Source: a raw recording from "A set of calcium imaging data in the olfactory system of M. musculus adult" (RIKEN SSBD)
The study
In vivo two-photon GCaMP imaging of sensory neurons, their axon terminals in glomeruli, and mitral/tufted cells, comparing activity during nasal airflow (natural breathing, artificial sniffing or continuous flow) and during odors at several dilutions.

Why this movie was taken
It is one of many recordings, not selected for what it shows; the series includes continuous and periodic airflow trials with this odor. It shows the olfactory bulb of a living mouse, inferred to be mitral/tufted cell dendrites in glomeruli; GCaMP variant not recorded. Odor (octylamine 1:100) and continuous airflow are inferred from file labels; the odor itself may be pulsed. Stimulus times are not recorded; onset near 54 s is inferred from signals in sampled trials of the series. Both panels show the same 509 x 24 µm strip, 0.66 µm per pixel. Top: fluorescence in gray, fixed contrast, lightly smoothed. Bottom: dF/F against the mean of 47-52 s, blurred by 4 µm: black no change, red +30%, yellow +80%, white +150% or more, blue -25%, cyan -50%. 207 frames, 0.106 s apart, each the mean of 3 scans, cover 47.0-68.8 s of a 76 s recording. No motion or bleaching correction; detector offset not subtracted.

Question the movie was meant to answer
Does the calcium signal along the strip change during the trial under continuous airflow, and if so when, where and in what direction?

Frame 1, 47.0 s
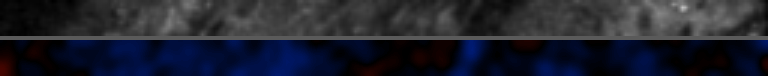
The strip crosses what are probably several glomeruli of a living mouse's olfactory bulb. There, axons of sensory neurons sharing one odorant receptor are known to release glutamate onto the apical tufts of mitral and tufted cells, the bulb's output neurons. Periglomerular and short-axon cells shape that exchange through inhibition, within and between glomeruli. Spikes and synaptic drive let calcium into the tufts, and GCaMP reports it as brighter fluorescence; a fall below baseline would suggest that ongoing firing has been suppressed.

Many olfactory sensory neurons also respond to the pressure of moving air, so breathing normally gives this circuit a rhythm. Continuous airflow should remove much of that phasic drive, and the trial asks what octylamine, an amine, then does in each glomerulus: excite, inhibit or nothing.

At present the network is probably at rest, before the inferred odor onset. Fine, streaky labelled neuropil fills most of the strip, with dark gaps that may be vessels or unlabelled cell bodies. Calcium sits slightly below the 47-52 s mean along broad stretches, with only faint, small patches above it. Since this moment belongs to the baseline itself, the dip probably reflects spontaneous fluctuation, with noise or slight tissue movement contributing, rather than odor inhibition.

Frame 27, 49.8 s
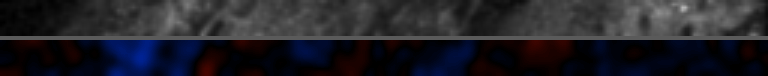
The network still looks at rest: calcium wavers around its mean without any stretch settling higher or lower. Neuropil across the slanted gaps brightens first, at about 47.5 s, by some 5-10% while the neuropil before the gaps is low. At 48.0 s they swap: some 50 µm bordering the gaps rises by roughly 10%, then falls below its mean by 48.3 s. That patch rises almost as much again at 48.7-49.2 s and is low now. The far bright region is slightly raised at about 48.5 and 49.4 s, so the strip does not rise and fall as a unit.

Such patchiness could reflect separate glomeruli, since mitral cells sharing one glomerulus are known to fire correlated spikes, partly through electrical coupling of their tufts [PMC3459005]. But changes this small and brief are within the flicker here, and slight movement could add to them. The farther slanted fibre also brightens faintly at 48.9-49.4 s without shifting sideways, perhaps a brief calcium event or a small focus change. This supports the earlier reading of dips as fluctuation rather than odor inhibition, and shows no clear residual airflow rhythm.

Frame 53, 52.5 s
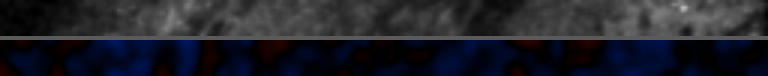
The output-cell tufts show no sustained response before the inferred odor onset; calcium keeps fluctuating weakly and ends slightly below baseline along much of the strip. The patch bordering the slanted gaps rises again, by roughly 5-10% near 51.5 s, and is below its mean by 51.9 s. Neuropil across the gaps is already raised at 51.1-51.2 s, when this patch is still near baseline.

Repeated rises in one place slightly strengthen the idea of a locally coupled group of tufts, perhaps one glomerulus, active spontaneously; they come at irregular intervals and establish no rhythm. The tissue shifts sideways by less than about half a micrometre, and the rises do not track those shifts, so sideways movement explains them poorly, though small focus changes remain possible. The farther slanted fibre brightens along its length at 50.8-51.6 s while keeping its place, so a calcium event in one process is possible there too. The present dip is too small and patchy to indicate inhibition.

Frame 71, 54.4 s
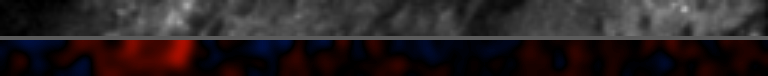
The tufts bordering the slanted gaps brighten once more, but not yet in a way that separates an octylamine response from spontaneous activity. Calcium there is below baseline at 53.8 s, near it at 54.1-54.2 s, then up by roughly 10-15% across about 60 µm at 54.3-54.4 s. The rise is strongest beside the gaps and stops there, as expected of the coupled tufts of one glomerulus, while the rest of the strip stays within its flicker.

The timing fits the inferred onset, but the same patch rose just as much earlier and fell back, so only persistence or further growth would favour an odor response. The dip at 53.8 s follows a weak rise at 53.5 s, and a similar dip came at 53.0 s; both look like fluctuation, not inhibition.

The farther slanted fibre brightens at 53.7-54.1 s and fades as the patch rises. It keeps its place and lacks a strong dim partner band, so a brief calcium event in one process is possible, though a small focus shift could also do it.

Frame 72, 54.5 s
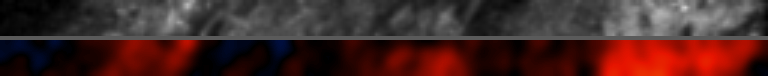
The output-cell tufts in the far bright region have now been strongly excited, probably by octylamine-driven sensory input. Calcium there jumps from about baseline to roughly 25-30% above it within one frame, along some 95 µm of neuropil. The rise starts at a sharp border with the dimmer neuropil, as expected if receptor-matched axons drive the coupled tufts of one glomerulus almost together. It is larger than any earlier fluctuation there. The fine texture stays in place as it brightens, with no dimming partner band, so tissue movement is a poor explanation.

A second group of tufts, about 50 µm wide beside the farther slanted fibre, rises by roughly 10-15%, while neuropil between it and the far region barely changes. The patch by the first slanted gaps stays raised but hardly grows. Its earlier rise was no larger than its spontaneous ones, so that lead is more likely chance than earlier drive. Weak dips elsewhere remain within the flicker, so lateral inhibition is not shown.

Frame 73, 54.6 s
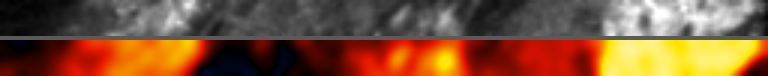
Octylamine is now probably driving several glomeruli at once, each with its own strength. In the far bright region, tuft calcium climbs from about 25-30% to roughly 100% above baseline in one frame, still stopping at the same sharp border. Such a steep rise suggests a synchronous burst of sensory input, perhaps amplified by coupling among the tufts. Small dark spots within it stay dark, as unlabelled cell bodies or vessels would.

The patch beside the first slanted gaps reaches roughly 50-60% and widens to about 80 µm, well beyond its earlier spontaneous rises. This makes an odor response the better reading there, although its small rise before the far region could still have been a chance fluctuation. Tufts beside the farther slanted fibre reach about 80% in two hot spots, possibly individual dendrites or small clusters.

Between these two groups, some 80 µm of neuropil stays near baseline, so excitation is selective; its faint dips are too small to show inhibition. Neuropil before the far region gains about 25%, from weak drive or out-of-focus light.

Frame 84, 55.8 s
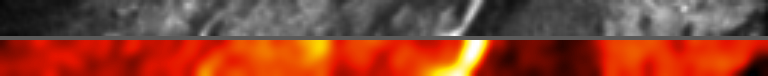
The output-cell tufts now fire in pulses rather than holding a steady response to octylamine. Calcium in the far bright region peaks near 130% above baseline at 54.8 s, falls to about 35-40% by 55.1 s, returns to about 115% by 55.4-55.5 s and is again near 35-40% at 55.8 s. The patch beside the first slanted gaps, at about 100% and then 90%, keeps the same time within a frame, so the two share a drive about 0.6-0.7 s apart. Odor pulses are the likeliest source, because no such rhythm was clear under airflow alone and 0.6 s is also the artificial sniff period used in this series. Local inhibition may sharpen each fall.

The neuropil across the gaps responds late: it is still within 10% of baseline at 54.7 s, then peaks at 55.05 s and again at 55.65 s, as the others are falling. No clear dip precedes its first rise, so later excitatory drive fits better there than release from inhibition. Neuropil before the far region reaches about 75% once, then stays at 10-30% without a comparable second peak, which suggests fast adaptation or inhibition rather than mere out-of-focus light.

The farther slanted fibre joins last, from 55.3 s, passing 150% in its core by 55.7 s while its neighbours keep their place. Late firing in one process is therefore likelier than movement, though a focus shift remains possible.

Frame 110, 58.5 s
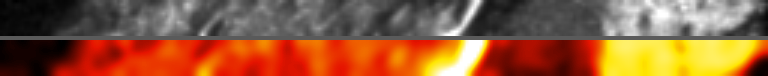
The output-cell tufts keep responding to octylamine in regular pulses. Calcium in the far bright region peaks at 56.0, 56.6, 57.2, 57.8 and 58.4 s, each time about 105-113% above baseline, and drops to 30-45% between them, so the drive repeats every 0.6 s with little loss there. Neuropil across the gaps reaches about 50% some 0.2 s after each of these peaks and falls to about 25-30% as its neighbours rise. Glomeruli therefore share one rhythm at different latencies, set by input timing or by inhibition between them. In other work, input onset times under artificial inhalation differ by 0.1-0.2 s between glomeruli [PMC8059884], so input timing alone could nearly suffice.

The patch before the first slanted gaps keeps the early phase but weakens, from peaks near 70% at 56.1 s to 35-40% by 57.9-58.5 s, and its troughs sink toward baseline. Adaptation or growing inhibition therefore affects it far more than the far region. Dim neuropil at its outer side fades from about 30% to nearly baseline over the same time.

The farther slanted fibre stays above 150% and hardly pulses, so its process is either firing continuously or clearing calcium slowly.

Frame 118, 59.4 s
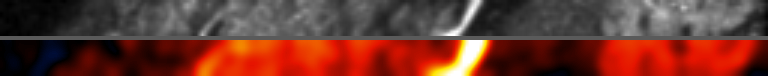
The output-cell tufts complete another full cycle of their pulsed response, and its two phases stay separate. Calcium in the far bright region falls from about 105% above baseline at 58.4 s to 35% at 58.7 s, regains about 100% at 59.0-59.1 s and drops to about 30% by 59.4 s. The patch before the first slanted gaps follows, from about 35% to 5%, up to 45% and down again. Peaks 0.6 s apart continue the earlier rhythm.

Neuropil across the gaps, with the thin process at its edge, instead peaks at 58.7 and 59.3 s, as the others fall. Its lag of about 0.2 s fits later sensory input or release from inhibition; landmarks holding their place argue against movement.

The patch's peak rises slightly, from about 36% to 46%, so its earlier decline has stopped: whatever adaptation or inhibition weakened it has reached a balance. Because calcium clears within 0.3 s elsewhere, the farther slanted fibre's persistent signal above 150% probably reflects sustained firing or slow local clearance, not indicator kinetics alone.

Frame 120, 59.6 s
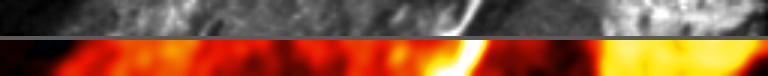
The output-cell tufts have entered another pulse of the octylamine response. Calcium in the far bright region climbs from about 30% above baseline at 59.4 s to roughly 55% at 59.5 s and 90-100% at 59.6 s, some 0.6 s after its last peak. The patch before the first slanted gaps rises in step, from about 10% to 40-45%, across some 90 µm. Both regain roughly their previous peaks, so any adaptation is not visibly deepening from cycle to cycle.

Neuropil across the gaps slides from about 35-40% to 20-25%, keeping its opposite phase. It was already past its peak, so ordinary calcium clearance could explain the fall without inhibition from its neighbours. The group of tufts before the farther slanted fibre brightens from about 30% to 60%, in time with the far region as in earlier pulses, and brightest in a small cluster, so these tufts too follow the early drive. Neuropil before the far region stays nearly flat, and the fibre remains above 150%.

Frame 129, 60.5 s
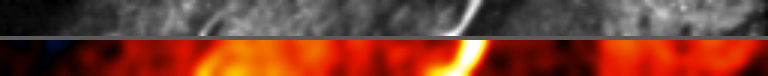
The output-cell tufts complete another cycle of the octylamine response and end it in the delayed phase. Calcium in the far bright region holds near 90-100% above baseline until 59.7 s, falls to about 30% by 60.0 s, regains 90-100% by 60.2-60.3 s, the tenth pulse since onset, and is near 35% at 60.5 s. The patch before the first slanted gaps keeps time, even at its dim outer edge, and peaks slightly higher, near 55%. Tufts before the farther fibre also keep the early phase.

Neuropil across the gaps gains modestly at 59.8-59.9 s, then reaches about 50% at 60.5 s as the others collapse. This renewed rise while its neighbours fall favours later input or release from inhibition over passive clearance. The falls are quick for GCaMP, but rhythmic movement is an unlikely source: the tissue barely shifts sideways with the pulses, neighbouring regions brighten at opposite times, and no such rhythm was clear before onset. The farther fibre remains above 150%.

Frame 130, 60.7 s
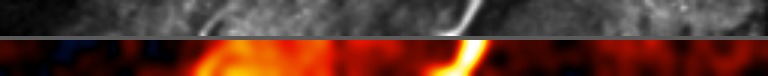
The output-cell tufts in the far bright region fall deeper than at any trough noted since the response began. Calcium there drops from about 35% to roughly 10-15% above baseline, where earlier lows stopped near 30-45%. The patch before the first slanted gaps also falls, to within about 5% of baseline, no deeper than its recent troughs, while the neuropil before the farther fibre dims below its usual low, so the early-phase groups go quiet together. This could mean that a pulse of drive was weaker or late, or that octylamine is ending; only the next expected rise, around 60.8-60.9 s, can tell these apart.

Neuropil across the gaps holds near 45-50% over some 80 µm, as expected of one glomerulus still in its delayed phase. Small dark spots in the far region keep their place as the tufts around them dim, which argues against sideways movement, though not a local focus change. The farther fibre remains near or above 150%.

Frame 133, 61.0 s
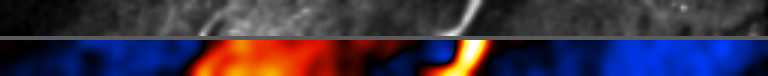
The early-phase output-cell tufts miss their next pulse and fall into suppression, so octylamine drive has probably ended, or a pulse has at least been skipped. Calcium in the far bright region slips from about 10-15% above baseline to just below it at 60.8 s, then to roughly 20-25% below by 61.0 s, when earlier cycles would have recovered. The patch before the first slanted gaps and neuropil beside the farther fibre also go below baseline.

This drop is broader and deeper than the pre-odor flicker, so tufts are probably losing ongoing firing, through feedback inhibition recruited by the odor, after-hyperpolarization or withdrawn sensory input. Bleaching is too slow to explain it; a focus shift is possible, though landmarks hold their place.

Neuropil across the gaps eases only to about 40-50%, outlasting its neighbours, perhaps through sustained firing, and might help inhibit them. The farther fibre stays above 150%, so suppression is not global.

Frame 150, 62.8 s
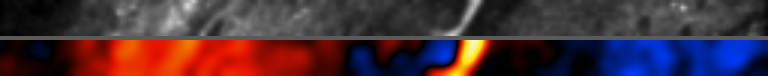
The early-phase groups of output-cell tufts, which pulsed together during octylamine, now part ways. Tufts in the far bright region sink to about 30% below baseline by 61.3 s, stay there until about 62.1 s and recover only to about 15% below by 62.8 s. The tufts beside the farther slanted fibre also dip, by up to 10%, so suppression is not confined to one glomerulus but is deepest there. Its duration of over 1.5 s suggests inhibition or reduced sensory input rather than a brief after-hyperpolarization. In other work, suppressed calcium in these cells nearly always came with reduced glutamate input [PMC8059884], which makes withdrawn excitation a strong candidate.

The patch before the first slanted gaps instead crosses baseline at about 61.4 s and climbs without pulsing to about 35-40%. This could be a delayed off-response or rebound from inhibition, although its sharpening texture leaves room for a focus change. Neuropil across the gaps fades slowly to about 20-25%; since the patch rises beside it, the idea that it inhibits that patch weakens.

The 0.6 s rhythm is gone, supporting the end of pulsed drive. The farther fibre declines by about a quarter but keeps its place and width, so its calcium outlasts the pulses by seconds.

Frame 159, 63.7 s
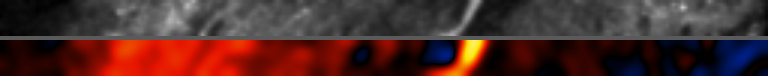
The output-cell tufts in the far bright region are coming out of suppression, so whatever silenced them is wearing off. Calcium there climbs smoothly from about 15% below baseline at 62.9 s to near baseline by 63.7 s, nearly three seconds after it first dipped. Its outer edge lags, still about 5-10% below. A gradual return without pulses fits waning inhibition or resumed ongoing firing better than a new burst of odor input, and the reversal argues against bleaching.

The patch before the first slanted gaps rises to about 45% at 63.3 s, then eases to about 30%, while neuropil across the gaps stays near 20%. Their excitation therefore outlasts their neighbour's suppression, so the two are probably not tightly linked.

The farther slanted fibre slips toward 80-100% but holds its place. The small dim band along its near side lies where tufts pulsed with the far region, and it returns toward baseline at the same time, so it is probably the same kind of suppression rather than a shifted fibre. That leaves slow calcium clearance or prolonged firing as the likelier source of the fibre's lasting signal.

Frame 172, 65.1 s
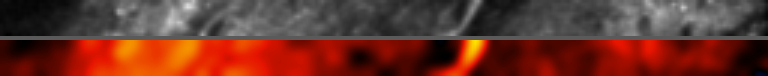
The output-cell tufts in the far bright region overshoot their recovery, so their earlier suppression has given way to mild excitation. Calcium there crosses baseline near 63.9 s and reaches roughly 20% above it by 65.1 s, strongest just inside the familiar sharp border, while the outer edge lags behind. Waning inhibition alone should stop near baseline, so rebound firing or renewed sensory drive probably adds to it. The climb takes over a second and shows no 0.6 s pulses, unlike the odor response.

The patch before the first slanted gaps also strengthens, from about 30% to 45-50%, and weak neuropil elsewhere gains slightly. Such a broad, slow rise could reflect a shared change in network excitability, though focus drift could contribute.

The farther slanted fibre eases to about 60-80% as the dim band beside it fills in. The band recovers with the far region, so its tufts are probably leaving suppression while calcium clears from the fibre, rather than a displacement reversing.

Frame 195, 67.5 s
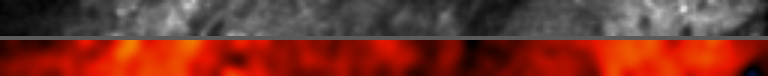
The output-cell tufts in the far bright region keep gaining calcium, from about 20% above baseline to roughly 35-40% by 67.5 s, over some 100 µm and still behind the same sharp border. With no 0.6 s pulses evident, this looks like a slow rebound or renewed tonic drive rather than another odor response. The patch before the first slanted gaps eases from about 45% to 35-40%, so the two groups converge from opposite directions, which weakens the idea of one shared rise in excitability.

The farther slanted fibre loses its signal unevenly: about 50% at 65.5 s, 20% at 65.9 s, 35% at 66.2 s, then near baseline by 67.5 s. It holds its place as it fades, so most of the loss is probably calcium clearing or firing ending. The brief drop and return near 65.9 s is too quick for clearance alone. Neuropil across the gaps brightens at 66.0 s, so a small focus shift may touch both. Whether the long signal was sustained firing or slow clearance stays open.

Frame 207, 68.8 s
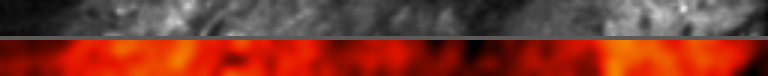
The output-cell tufts settle into a raised state instead of returning to rest. Calcium in the far bright region still creeps up, from about 37% to 42-45% above baseline, behind its sharp border, and the patch before the first slanted gaps holds near 40%. No 0.6 s pulses appear, so hidden fast pulsing is unlikely here. Renewed tonic firing or a long-lasting network after-effect would fit, but a slow focus drift cannot be excluded, and the movie ends before any return.

Neuropil across the gaps rises from about 20-25% to 35% at 68.0 s, then eases to about 30%. The slanted process at its edge sharpens at the same moment, so part of that step is probably a focus shift.

Over the trial, then, the far region goes from pulsed excitation to suppression to slow excitation, while the patch recovers from suppression sooner: glomeruli apparently share the odor but differ in what follows. The farther fibre stays near baseline.

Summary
In the olfactory bulb, sensory axons sharing one receptor excite the mitral/tufted tufts of one glomerulus, while local interneurons shape the output. GCaMP reports the tufts' calcium. From 47.0 to about 54.4 s the probable glomeruli only flickered, by about 10% and without a clear rhythm. At 54.5-54.6 s, probably as octylamine arrived, several were excited; the far bright region reached about 130% above baseline by 54.8 s. It then pulsed ten times, every 0.60 s, until 60.3 s, in step with the patch before the first slanted gaps, while neuropil across the gaps peaked about 0.2 s later. The far region's peaks shrank little; the patch's fell from about 100% to 36-55%. After 60.7 s the pulses stopped. The far region sank to about 30% below baseline (61.3-62.1 s), recovered by about 64 s and climbed to 40-45% by 68.8 s. The patch dipped only briefly, then stayed roughly 30-50% above baseline. One fibre exceeded 150% from about 55.7 s without clear pulses and faded by 67.5 s.

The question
The movie answers this largely for when, where and in what direction. Calcium clearly changes, and the direction depends on place and time. Excitation starts at 54.5 s and is strongest in the far bright region. At 59.6 s most of the strip is raised, unequally. At 62.8 s the far region is about 15% below baseline while the patch beside the gaps is 35-40% above; at 68.8 s both are near 40%. A repeat trial of the same strip shows the same pulses, lag, suppression and slow rise, so they are tied to the stimulus rather than to chance drift. Under periodic airflow the far region already pulses every 0.6 s before the odor; here it does not, so continuous airflow removed that rhythm and the odor itself was probably pulsed. The sharp borders and opposite signs argue against bleaching or one global shift. The cause is less certain: stimulus times are unrecorded, the only air-only stretch is the one before onset, and focus change may add to the slow late rises. Glomerular boundaries and cell type are inferred.

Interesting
1. Neighbouring regions pulse out of phase, about 0.2 s apart. On the first pulse the later one stays near baseline before rising, which favours later excitation over release from inhibition. In other work, onset latencies of sensory input differ by 0.1-0.2 s between glomeruli [PMC8059884]. I am confident of the lag, less of its cause. Record the odor valve; image sensory axons alongside tufts, and silence short-axon or periglomerular cells.

2. After the pulses, the far region is suppressed for about three seconds and then overshoots, while the patch soon recovers. This could mean glomerulus-specific inhibition followed by rebound, or withdrawn sensory input; elsewhere, suppressed tufts nearly always showed reduced glutamate input [PMC8059884]. I am confident of the suppression, moderately of the rebound as calcium. Image glutamate and calcium together, use a calcium-insensitive reference dye and longer recording, and test local GABA receptor block.

3. The slanted fibre brightens about a second after the first responders, barely pulses, and decays over several seconds after the pulses end. It does so in the repeat trial and under periodic airflow too, and keeps its place and width, so a chance focus shift is unlikely. It could be a dendrite or axon that fires late and long, or one that clears calcium slowly. I am fairly confident of an odor-linked calcium response, not of its source. Volumetric imaging with a structural marker, then patch recording from its cell, would decide.

